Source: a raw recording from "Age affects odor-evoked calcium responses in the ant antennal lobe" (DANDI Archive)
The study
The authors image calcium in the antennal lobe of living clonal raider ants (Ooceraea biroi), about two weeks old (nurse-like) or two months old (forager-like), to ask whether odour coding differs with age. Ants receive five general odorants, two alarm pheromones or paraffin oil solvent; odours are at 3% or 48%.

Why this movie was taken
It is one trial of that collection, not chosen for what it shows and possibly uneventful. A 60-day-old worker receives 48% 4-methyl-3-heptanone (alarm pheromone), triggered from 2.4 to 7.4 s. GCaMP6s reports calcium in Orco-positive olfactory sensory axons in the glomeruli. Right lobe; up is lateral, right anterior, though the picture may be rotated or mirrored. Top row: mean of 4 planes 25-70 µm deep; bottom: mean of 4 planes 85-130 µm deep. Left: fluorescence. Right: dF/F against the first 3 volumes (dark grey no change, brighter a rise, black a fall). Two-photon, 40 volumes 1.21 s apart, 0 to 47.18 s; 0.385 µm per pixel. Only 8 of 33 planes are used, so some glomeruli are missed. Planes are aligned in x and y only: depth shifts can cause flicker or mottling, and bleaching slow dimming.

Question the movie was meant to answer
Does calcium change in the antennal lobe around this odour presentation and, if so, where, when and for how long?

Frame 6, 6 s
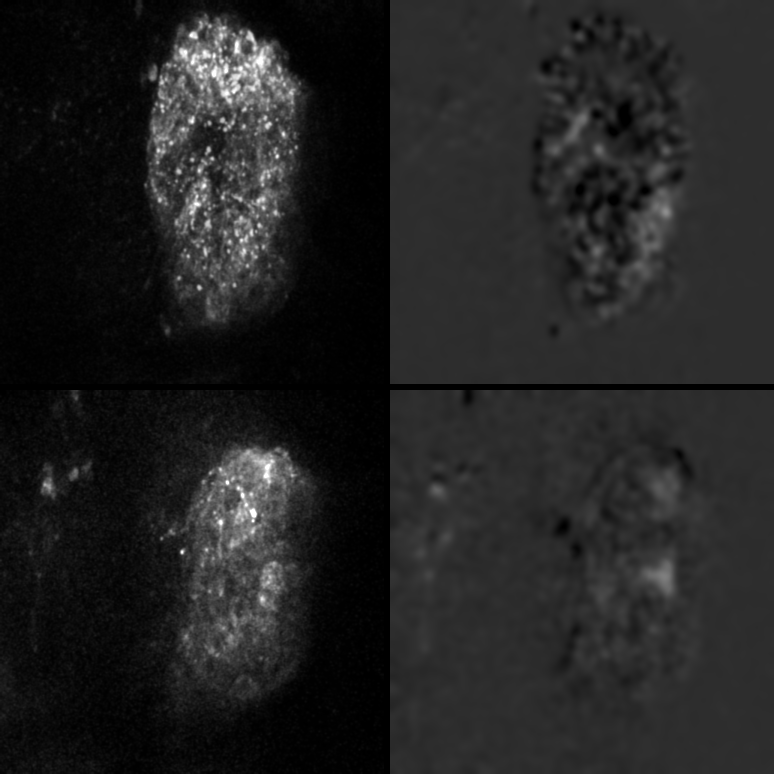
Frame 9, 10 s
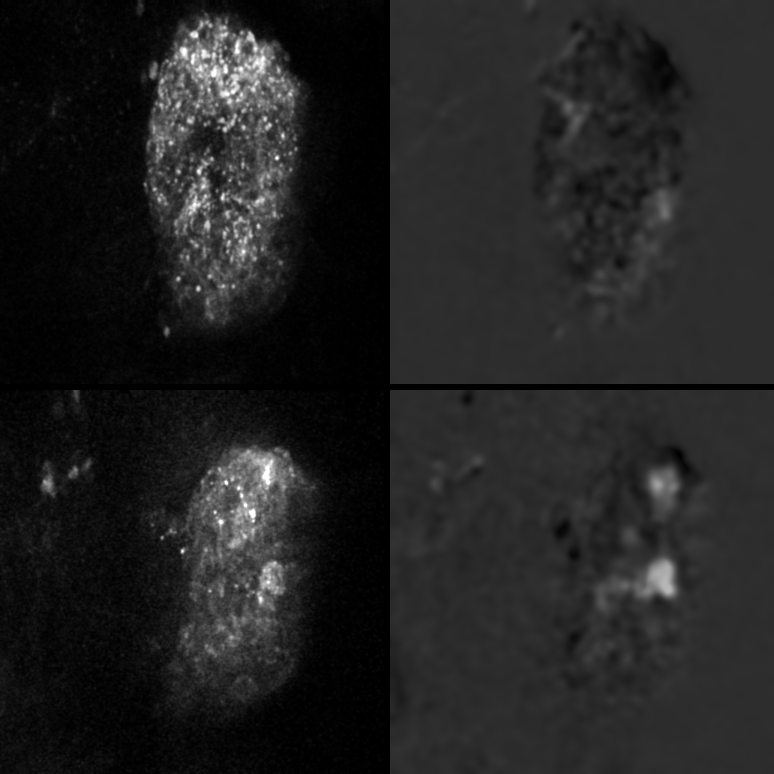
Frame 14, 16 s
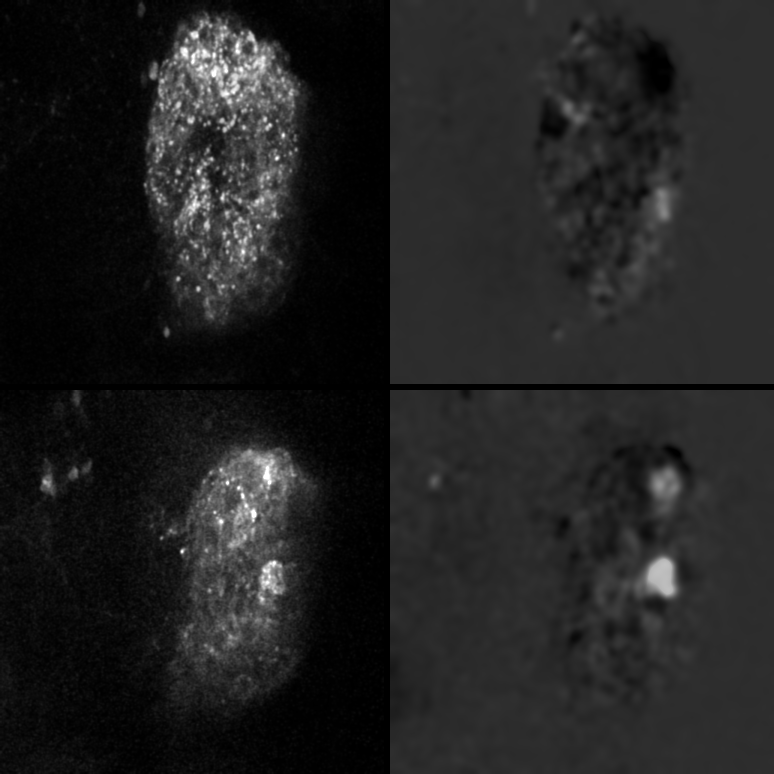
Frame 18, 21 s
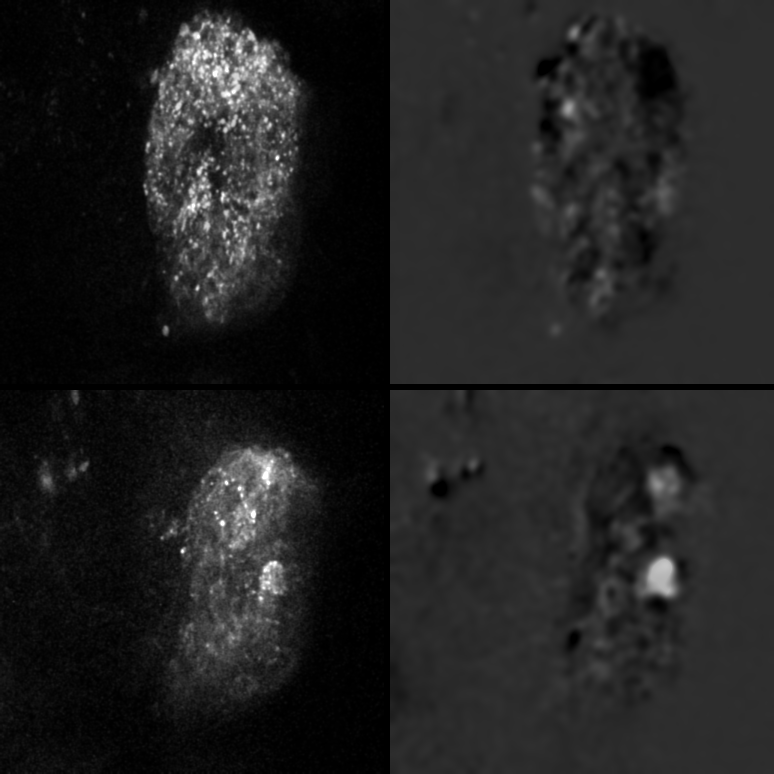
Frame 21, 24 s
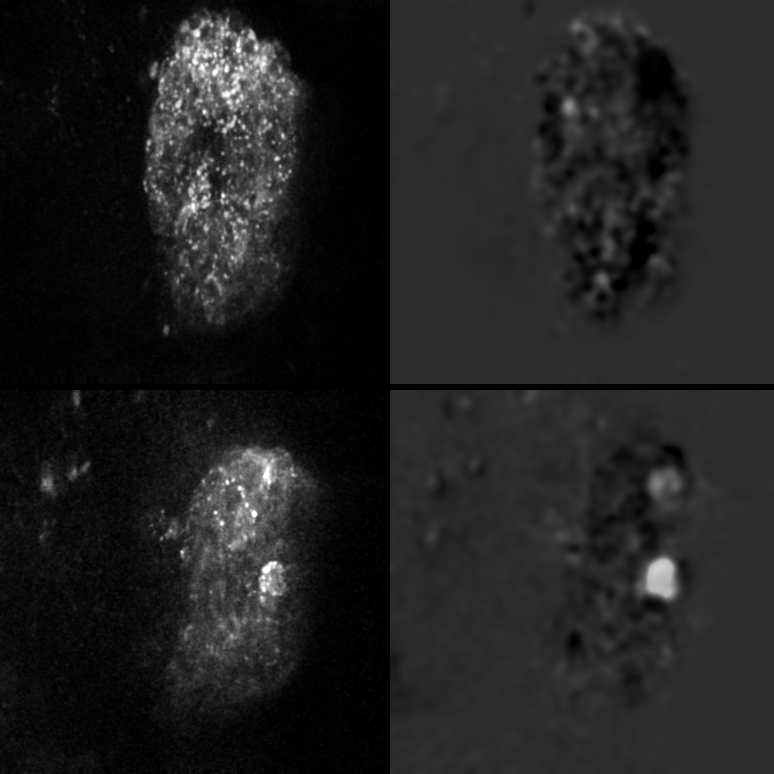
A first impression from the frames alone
The dominant terminals build calcium for about 17 s after the pulse ends and are still raised at 47 s. Frames show a compact patch, faint at 5 s and clear at 6 s, that climbs after the trigger ends at 7.4 s. My notes put it near 60% above baseline at 10 s, nearly double baseline at 24 s and about 31% at 47 s. GCaMP6s normally decays within seconds (established), so sensor decay cannot explain a late rise. Inference: lingering or slowly released odorant, self-sustained receptor-neuron firing, slow calcium clearance, or presynaptic facilitation or disinhibition as other input wanes. Tissue shifts may alter the size and exact time of the peak, but the patch persists through several of them.

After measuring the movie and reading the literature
Ant alarm-odour signal long outlasts the puff
In four of four recordings from three older ants, a five-second puff of alarm pheromone made one spot in the smell centre stay bright for at least half a minute, but the slow climb to a peak at 24 seconds, seen in one recording, is mixed up with tissue movement, and how long the odour itself lingered was never measured.

What cannot be tested comes first. Odour at the antenna was not recorded, no solvent, low-dose or young-ant movie was available, and eight sparse planes do not allow depth correction. The cause of the long signal is therefore inferred.

What is seen is solid. In this older ant, a compact patch of receptor axons rose by 0.58 at 7.3 s, 0.78 at 10.9 s and about 1.0 by 16-18 s, and was still 0.40 above baseline at 47 s, while nearby tissue dimmed slightly. Randomly placed discs of the same size do not approach this. A repeat in the same ant and two other ants show the same: persistence in 4 of 4 movies, 3 ants. The repeat is weaker evidence, because its baseline lies at another depth.

How long it builds up is less secure. Until about 17 s the patch keeps its texture while brightening, as calcium would. After that its texture changes, its south-east quadrant dims while the north gains, and the fall after 24.2 s coincides with a lobe-wide dimming. A depth shift is the simplest account of the late climb. Evidence points the other way too: an ROI chosen only from early frames still peaks at 24.2 s, and a larger ring-normalised ROI keeps rising. In the other three movies the usable-frame maxima fall at 13.3, 14.5 and 16.9 s, although ant C is a plateau still near maximum at 25 s. A clear rise over 9.7-16.9 s appears in two of four movies.

The signal is not what every odour produces. At the registered site, isopropanol in what is probably ant B stayed at or below about 0.25 and was near zero by 30 s; propionic acid in ant A faded by about 20 s before motion spoiled the record. That is two movies only.

Late odour explains much of the rise. Responses begin 2.4-3.6 s after the trigger, the paper gives a 3 s delay and measures its peak at 9.7-15.7 s, so the pulse probably ends near 10-11 s at the antenna. For persistence, moth work is the nearest guide: previously reported sustained pheromone responses were traced to odour held by tubing, yet some sustained activity remained and was judged physiological. Both fit here; lingering odour is favoured, not shown. Drosophila receptor axons also show prolonged calcium.

The source paper plots this odour's time courses, according to its captions, but in the text read discusses slow decline only for 3-hexanone. Persistence is confirmed; a 17 s post-pulse build-up is not.

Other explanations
1. Motion or focus alone produces the whole response: about 2%; exceeds null discs and repeats in 4 of 4. In ant C some null discs late are as bright (maximum 1.40), so only its ROI's 97.5th-percentile test passes late (1.14 vs 0.55). Motion as main cause of the 17-24 s climb and the 24-25 s drop: about 65%; the early-chosen ROI result lowers this.
2. Persistent receptor activity or self-sustained firing after odour has gone, as main cause: about 25%. For: fitted taus roughly 25-100 s, moth precedent, lasting signal for this odour only. Against or open: pheromone lingering predicts the same and odour was not measured.
3. Slow calcium clearance or sensor decay alone: about 5%; cannot cause a rise; isopropanol response at the matched site was back near zero by 30 s, though it was small.
4. Presynaptic facilitation or disinhibition: about 3%; nothing here tests it.
5. Two neighbouring glomeruli with different kinetics inside the ROI: about 10%, could coexist; quadrants diverge, but tilt or depth explains that equally well.

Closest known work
PMC11265976 (opened; source): same ants, odour and axons; plots these responses, per caption; does not discuss their persistence in text read.
PMC11449909 (opened): nearest for the mechanism. Moth pheromone receptor neurons: previously reported sustained responses attributed to odour-tubing interaction, yet remaining sustained activity could exceed 15 min. Same: pheromone receptor neurons outlasting a pulse. Differs: moth, antennal spikes, controlled delivery.
PMC5960692 (opened): Drosophila receptor-axon calcium has 'prolonged' responses; most positive ones reach baseline within the 20 s recording. Differs: species, general odours, sensor.
Left as new: only the measured duration for this alarm odour at one site in 3 older ants. The earlier Hart et al. study (source ref. 18) could not be opened.

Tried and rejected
Could processing have made it? Display gamma: no, inverted. dF/F panel baseline: no, fluorescence itself was measured. Averaging 4 planes 15 um apart dilutes the response and lets depth shifts swap which tissue is sampled: this cannot create the 4-of-4 persistence but could create or move the late peak. Bleaching: wrong direction. In-plane drift: under 0.85 px in the main movie. Principal components showed drift but had too few baseline frames to regress out. The automatic isopropanol ROI was motion at the other edge and was replaced by a registered ROI. ROI selection bias: re-chosen from early frames, result kept. The same-ant repeat has no baseline frame matching the later depth (correlation at least 0.8), so its absolute values are weak.

